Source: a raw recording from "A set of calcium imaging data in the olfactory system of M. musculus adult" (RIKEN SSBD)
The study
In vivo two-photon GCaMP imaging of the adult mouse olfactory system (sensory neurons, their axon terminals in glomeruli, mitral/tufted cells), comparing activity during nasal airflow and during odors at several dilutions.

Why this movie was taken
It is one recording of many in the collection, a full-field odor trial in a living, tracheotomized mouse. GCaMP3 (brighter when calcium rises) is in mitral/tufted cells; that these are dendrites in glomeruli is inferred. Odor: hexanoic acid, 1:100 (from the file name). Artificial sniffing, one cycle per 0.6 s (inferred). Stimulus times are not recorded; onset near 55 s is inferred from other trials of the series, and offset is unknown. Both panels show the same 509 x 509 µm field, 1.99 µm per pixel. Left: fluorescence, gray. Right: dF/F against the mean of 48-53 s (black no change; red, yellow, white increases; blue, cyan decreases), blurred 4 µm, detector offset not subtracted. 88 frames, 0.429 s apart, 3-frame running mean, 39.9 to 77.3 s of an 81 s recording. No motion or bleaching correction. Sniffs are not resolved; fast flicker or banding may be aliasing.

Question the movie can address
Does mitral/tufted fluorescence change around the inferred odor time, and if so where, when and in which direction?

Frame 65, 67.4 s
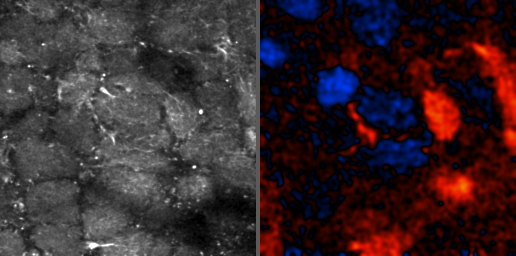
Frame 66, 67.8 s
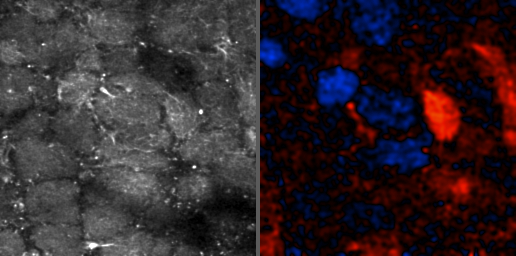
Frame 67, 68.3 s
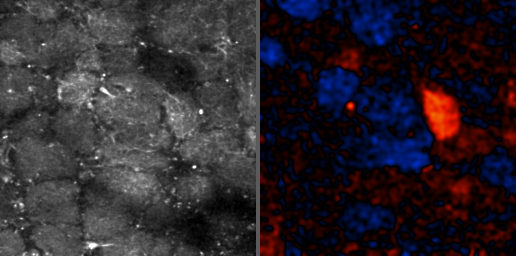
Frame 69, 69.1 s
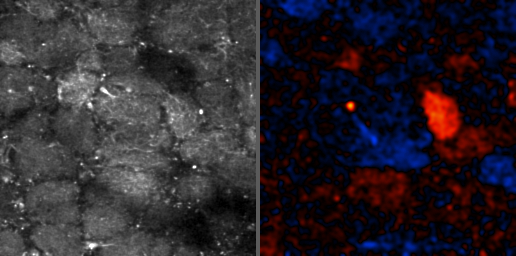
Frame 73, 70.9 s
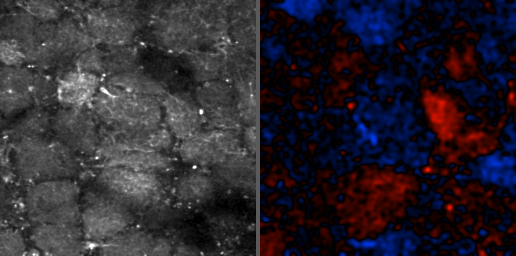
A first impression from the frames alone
Opposite offset responses at the two ends of an apparent single process. Seen: the body and process are excited during odor. As they drop below reference at 68.3-69.6 s, the spot at the tip brightens to a compact peak near 69.6 s, then largely fades by 70.9-71.7 s. At 69.1 s the lowered process seems to lead to the bright spot. If they are one cell, a distal compartment gains calcium while the rest is below its resting level, implying local dendritic input or release from inhibition. If not, the spot is a small juxtaglomerular cell excited at offset. The split recurs in repeats, per the notes.

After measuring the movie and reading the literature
Small neighbour cell may fire again after odor
In one mouse olfactory bulb, in 3 of 3 repeats of one odor, a spot about 10 micrometres wide at the tip of a branched cell's process brightens late during the odor and again when the odor seems to end, while the branched cell drops below its resting level; the spot is more likely a separate small neuron than the far end of that cell, but this was not traced.

The test that would settle this, tracing the process in depth or filling the cell, cannot be run on these movies. What follows is one spot beside one branched cell, in 3 of 3 trials of one odor in one animal.

During hexanoic acid the branched body and its process roughly double in brightness, then fall about 20% below rest as the odor apparently ends. A spot at the process tip instead flares and fades within a few seconds. The first reader saw this correctly. In main the spot goes from dF/F 0.29 to 1.08, peaking at 69.5 s; the other two trials peak at 0.62 and 1.13 at the same place.

The note missed that the spot also responds during odor, as strongly as the body but 0.8-1.1 s later. When the body has already risen by 0.34-0.42, the spot has barely moved (0.05 or less). It is a delayed ON followed by a transient OFF.

Is it the same cell? Probably not. The body's time course explains 95-99% of the variance at four other sites of the branched cell but 45-57% at the spot, in every trial. Timing and OFF sign change within about 10 um, close to the resolution limit. The spot is 9-13 um wide, like a small juxtaglomerular soma (established knowledge). Against this, it lies in line with the process, and fast fluctuations are mixed: detrended spot-body correlation during odor is 0.38, 0.02 and 0.65, and the last survives removal of distant sites. I therefore put a separate cell or foreign neurite at 0.78 and an isolated compartment at about 0.17.

Could the data handling make it? The 3-frame running mean blurs times to about 0.4 s but equally at all pixels, so it cannot produce a lag between sites. The excerpt covers the whole event. The colour display does not create it, since gray frames show it. A single plane does merge structures at slightly different depths, so the apparent continuity of spot and process could itself be a product of projection. Lateral motion is excluded in practice; axial motion was not measured directly.

Seen: timing, sign, place, repetition. Untested: cell type, true odor offset and mechanism. The flare coincides with the neighbouring tuft's release from suppression, a correlation only.

The nearest paper opened, PMC3578271, already reports OFF responses in 3% of responding juxtaglomerular cells. Left as new is one cell-sized site with both a late ON and an OFF, beside an oppositely behaving process. The source paper was not readable. A reproducible but modest example.

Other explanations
1. One cell with an isolated distal compartment: about 0.17. For: collinear contact, trial 1 fluctuations, shared component. Against: late onset while the body is strongly active, sharp change, poor fit by the body's trace in 3 of 3 trials. It would need a compartment nearly uncoupled from its own process.
2. Motion bringing a bright structure into plane: about 0.03. Against: displacement at most 0.25 px, same centroid, quiet ring, 3 of 3 repeats. Axial movement was not measured directly.
3. Display or normalisation artefact: about 0.02. Against: visible in gray frames.
The fall of body and process to about -0.2 after odor is seen in 3 of 3, but nearby lower tuft falls too (-0.1 to -0.19), so part may be surrounding signal.

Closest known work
Nearest, PMC3578271 (opened): in vivo two-photon imaging of mouse juxtaglomerular neurons. Same: single cells with transient calcium rises at odor offset, checked with three stimulus durations; 3% of 1073 responding cells were OFF; responding cells lie mostly within 20 um of a glomerulus. Differs: synthetic dyes; the passages I read do not describe one cell with both ON and OFF. What is left as new: one example of a delayed ON plus OFF site touching a process that goes below rest.
PMC6397951 (opened): juxtaglomerular onset latencies depend on glomerulus, spread about 150 ms. Differs: our lag is 0.8-1.1 s, measured with slow scanning and indicator.
PMC4219419 (opened): tufted cells with fast on/off kinetics; no matching case in the passages read.
PMC5719977 (opened): Thy1-GCaMP3 mitral somata; nothing matching in the passages read.
PMC7704106 (abstract in a check, not opened): local spikes in granule cell spines; different cell and scale.
PMC6597857, PMC5247448: seen in searches, not opened.

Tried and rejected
Motion: registration, ON/OFF centroids, ring, rejected. Spot as body trace plus textured-tuft signal: R2 0.51-0.60, rejected. Plateau correlation of 0.64-0.85 between spot and body: mostly slow shared decline; after quadratic detrending 0.02-0.65, so inconclusive, with trial 1 against my reading. Prestimulus correlation: favours separate cells in 2 of 3 trials, ambiguous in main. Field search for reproducible OFF transients: 2 sites, this one (0.68, 0.33, 0.31) and a weak one at (129,99) (0.08-0.17); glomerular-scale weak OFF areas exist but do not resemble it. OFF size against trial order: 1.13, 0.62, 1.08, no trend with only 3 trials (order assumed from file names).

